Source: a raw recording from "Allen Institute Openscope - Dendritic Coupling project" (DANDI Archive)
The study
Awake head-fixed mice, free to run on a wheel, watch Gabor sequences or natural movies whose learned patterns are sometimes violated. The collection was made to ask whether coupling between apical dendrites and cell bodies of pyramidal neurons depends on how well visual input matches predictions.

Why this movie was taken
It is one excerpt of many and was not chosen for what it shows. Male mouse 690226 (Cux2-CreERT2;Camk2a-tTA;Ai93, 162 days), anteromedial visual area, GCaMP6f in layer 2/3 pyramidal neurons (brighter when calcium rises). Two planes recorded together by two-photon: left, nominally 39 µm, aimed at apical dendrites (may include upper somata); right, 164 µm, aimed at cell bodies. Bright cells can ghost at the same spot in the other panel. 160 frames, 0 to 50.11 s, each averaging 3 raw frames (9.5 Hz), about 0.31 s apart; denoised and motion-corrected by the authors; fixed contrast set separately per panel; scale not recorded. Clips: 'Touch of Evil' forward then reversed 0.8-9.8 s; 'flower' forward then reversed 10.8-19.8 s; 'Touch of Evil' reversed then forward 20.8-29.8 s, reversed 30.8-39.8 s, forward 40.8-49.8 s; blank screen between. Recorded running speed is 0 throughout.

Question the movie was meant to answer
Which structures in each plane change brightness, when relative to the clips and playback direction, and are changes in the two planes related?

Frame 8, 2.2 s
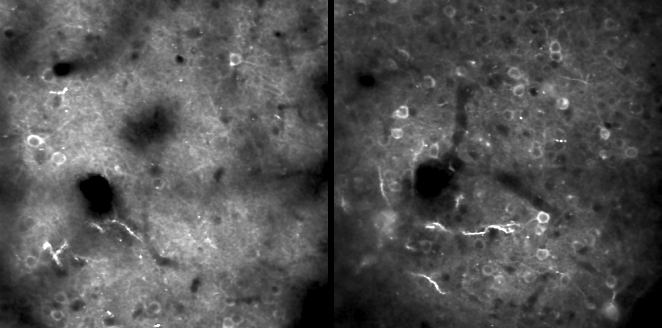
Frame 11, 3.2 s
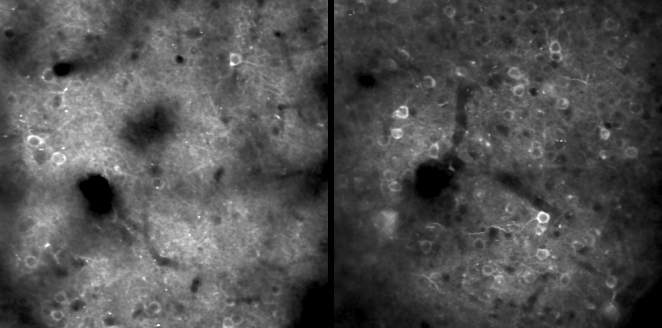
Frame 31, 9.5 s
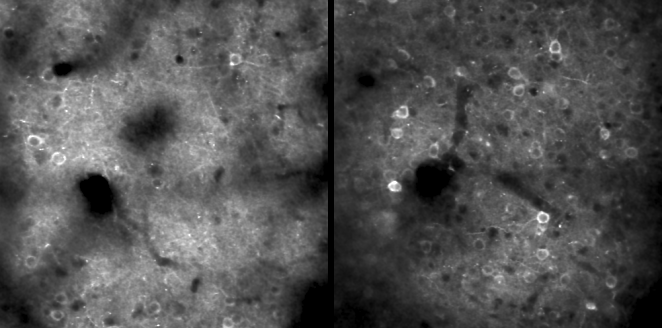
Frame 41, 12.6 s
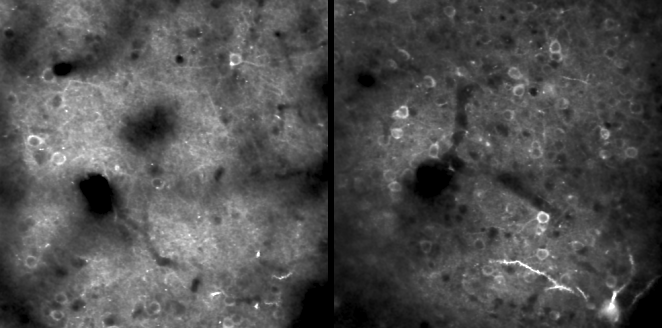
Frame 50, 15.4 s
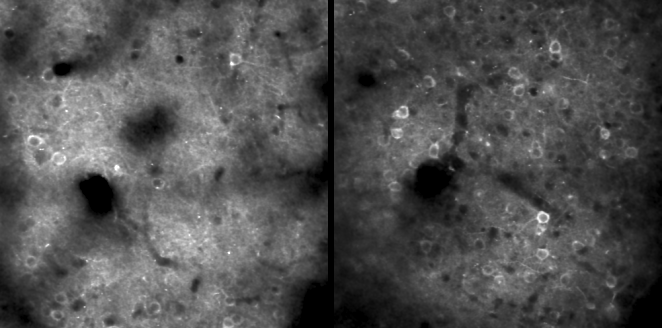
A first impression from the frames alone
Distant bead-like puncta flash with the neuron beside the large vessel: possible axonal boutons. Frames: the three beads are bright at 2.2-2.8, 8.5, 25.8 and 35.6-35.9 s, and weaker at 26.8, 36.6 and 45.7 s. These are the times when the neuron beside the large vessel fires or has just fired; the beads are dim in most other sampled frames. A second small pair of puncta lights at 2.2 and 35.6-35.9 s. The notes do not mention either. Inference: regular beads without a continuous shaft suggest varicosities of a local axon collateral, although a grazing dendrite or spines are possible. If confirmed, soma, dendrites, presumed tuft and axon of one cell could be followed in one recording, including whether boutons respond when the tuft is weak.

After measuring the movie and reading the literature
Distant bead row follows one neuron across days
In one mouse's visual cortex, a row of tiny dots far from one neuron lit up in all 13 of that neuron's detected events over three days, as expected if the dots are swellings on its own axon, although the axon itself was not traced.

What is untested comes first: nobody has traced an axon from this cell to these beads. Pooling 13 firing events from three sessions found no path joining them to the arbor, and there is no z-stack or single-cell label. That the beads are boutons is inference; that they follow this neuron is measured.

A pyramidal neuron beside the large vessel fires five times in the 50 s clip. Each time its thick branches brighten, so does a row of three small beads far across the deep plane, with r = 0.95 against at most 0.24 in 145 time-shifted controls. When events are defined from the arbor alone, all three beads respond in 5 of 5 and never peak elsewhere. The reader's 'weaker' frames are decay tails.

The same field was recorded one and two days later. After registration, the row appears in the same tissue place. Over all 13 events, bead 1 responds in 13, bead 2 in 12 and bead 3 in 9, with every shortfall on the middle day; a punctum the reader did not list, at (117,187), responds in 13. The lower-right pair responds in only 6 of 13, so that part of the finding does not generalise. Using the beads as a seed recovers the neuron's arbor in 3 of 3 sessions.

An optical echo is unlikely. The shallow plane has no signal there, the middle bead is brightest and a saturated soma has no such row. Deep panels of four movies show no excess of row-aligned triplets (19 rows, 26 columns); shallow panels do (19 versus 6), which I note against my reading. Averaging three raw frames blurs timing but cannot place beads in one tissue spot on three days. Denoising could smooth transients and cannot be checked. Display clipping compresses main-movie bead amplitudes.

Boutons on a local collateral fit best, about 75%: small discrete spots, well beyond the visible tips of a thick, spiny branch. With an assumed 400 um field they are some 225 um out and 4.5 um apart, about twice the published mean density of another mouse cortical axon. A thin distal dendrite, about 16%, is not excluded: there is a faint tail.

This is expected biology: boutons take up calcium with spikes, and layer 2/3 neurons have extensive local axons. The nearest work I opened compares boutons on single long-range axons and finds heterogeneity. What is left is one example, in one cell of one mouse, of putative local boutons seen alongside their presumed parent dendrites in a public dataset. Whether tuft and boutons decouple cannot be told.

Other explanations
1. Distal dendrite of the same cell grazing the plane, or its spines, about 16%. For: faint tail; spacing denser than average boutons. Against: far beyond the visible branch tips; no visible thick shaft; discrete beads on 3 of 3 days. Test needed and unavailable: z-stack tracing.
2. A different, co-active neuron or its axon, about 7%. For: shared visual drive; the untraced gap. Against: 13 of 13 events under movies and Gabors with no unmatched bead peak; r 0.95, 0.85, 0.86. Outside events r is 0.77 over 80 frames, but slow shared drift may contribute. Test unavailable: labelling; the full session was not examined.
3. Optical, scan, crosstalk or registration artefact, about 2%. For: the row is nearly parallel to the image rows; shallow panels show more co-active equally spaced triplets along rows (19) than columns (6) over four movies. Against: in deep panels rows are not favoured (19 versus 26 columns); the middle bead is brightest; a saturated soma shows no such row; no signal there in the shallow plane; beads move with tissue by 6-10 px between days.
4. Authors' denoising: not testable without raw frames; it could smooth transients, but reproducible positions in three separate recordings make invention unlikely.

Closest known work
Nearest: PMC12488484 (opened at passages): GCaMP6s imaging of several boutons on the same corticostriatal axon in awake mice over days. Same: bouton transients compared along one axon. Differs: long-range axons; no parent soma or dendrites in the passages read; boutons often heterogeneous. Left as new: putative local boutons followed together with the dendrites of the presumed same cell, for one neuron.
- PMC6664352 (opened at passages): review; bouton calcium accompanies spiking, and boutons of one neuron vary more than 10-fold in amplitude.
- PMC10192216 (opened at passages): OpenScope data; highly correlated ROIs may belong to one process. No axons.
- PMC8821665 (opened at passages): each reconstructed mouse L2/3 neuron had an extensive local axon. Anatomy, barrel cortex.
- PMC6966497 (opened at passages): bouton density, structure only.
- PMC5792425 (opened at passages): V1 L2/3 bouton structure; calcium imaging of neurons, not boutons.
- PMC10860604 (opened at passages): somata and apical dendrites not from the same neurons.

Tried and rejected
- Crosstalk from the shallow plane: not found at the bead spots.
- Chance synchrony: 145 shifts and 400 control boxes in each of three sessions, none reaching the bead value.
- Lower-right neuron as source: r 0.17.
- Circular event choice: an earlier wide branch box gave extra peaks in rec_15985631 at frames 1, 42, 52, 138 without beads. With five arbor boxes defined independently of the beads, only frame 123 is a neuron event, so the extras are taken as other structures in the wide box.
- The averaged bead box passed 6 sigma at only 3 of 7 events in rec_15985607.
- Axon trace pooling 13 events: negative.
- Small pair as a stable part of the axon: rejected, 6/13 events.
- Puncta at (143,260), (237,194) and tail at (139,217): inconsistent across events.
- Blob at (17,17) in rec_15985631: single event, not used.
- Percentile in a check is spoiled by blank-pixel NaNs, not used.
- Seeding other cells mostly gave nearby processes or other somata, although a few small distant blobs also appeared.
- Triplet search tolerances differ by direction, so diagonal counts are not comparable.

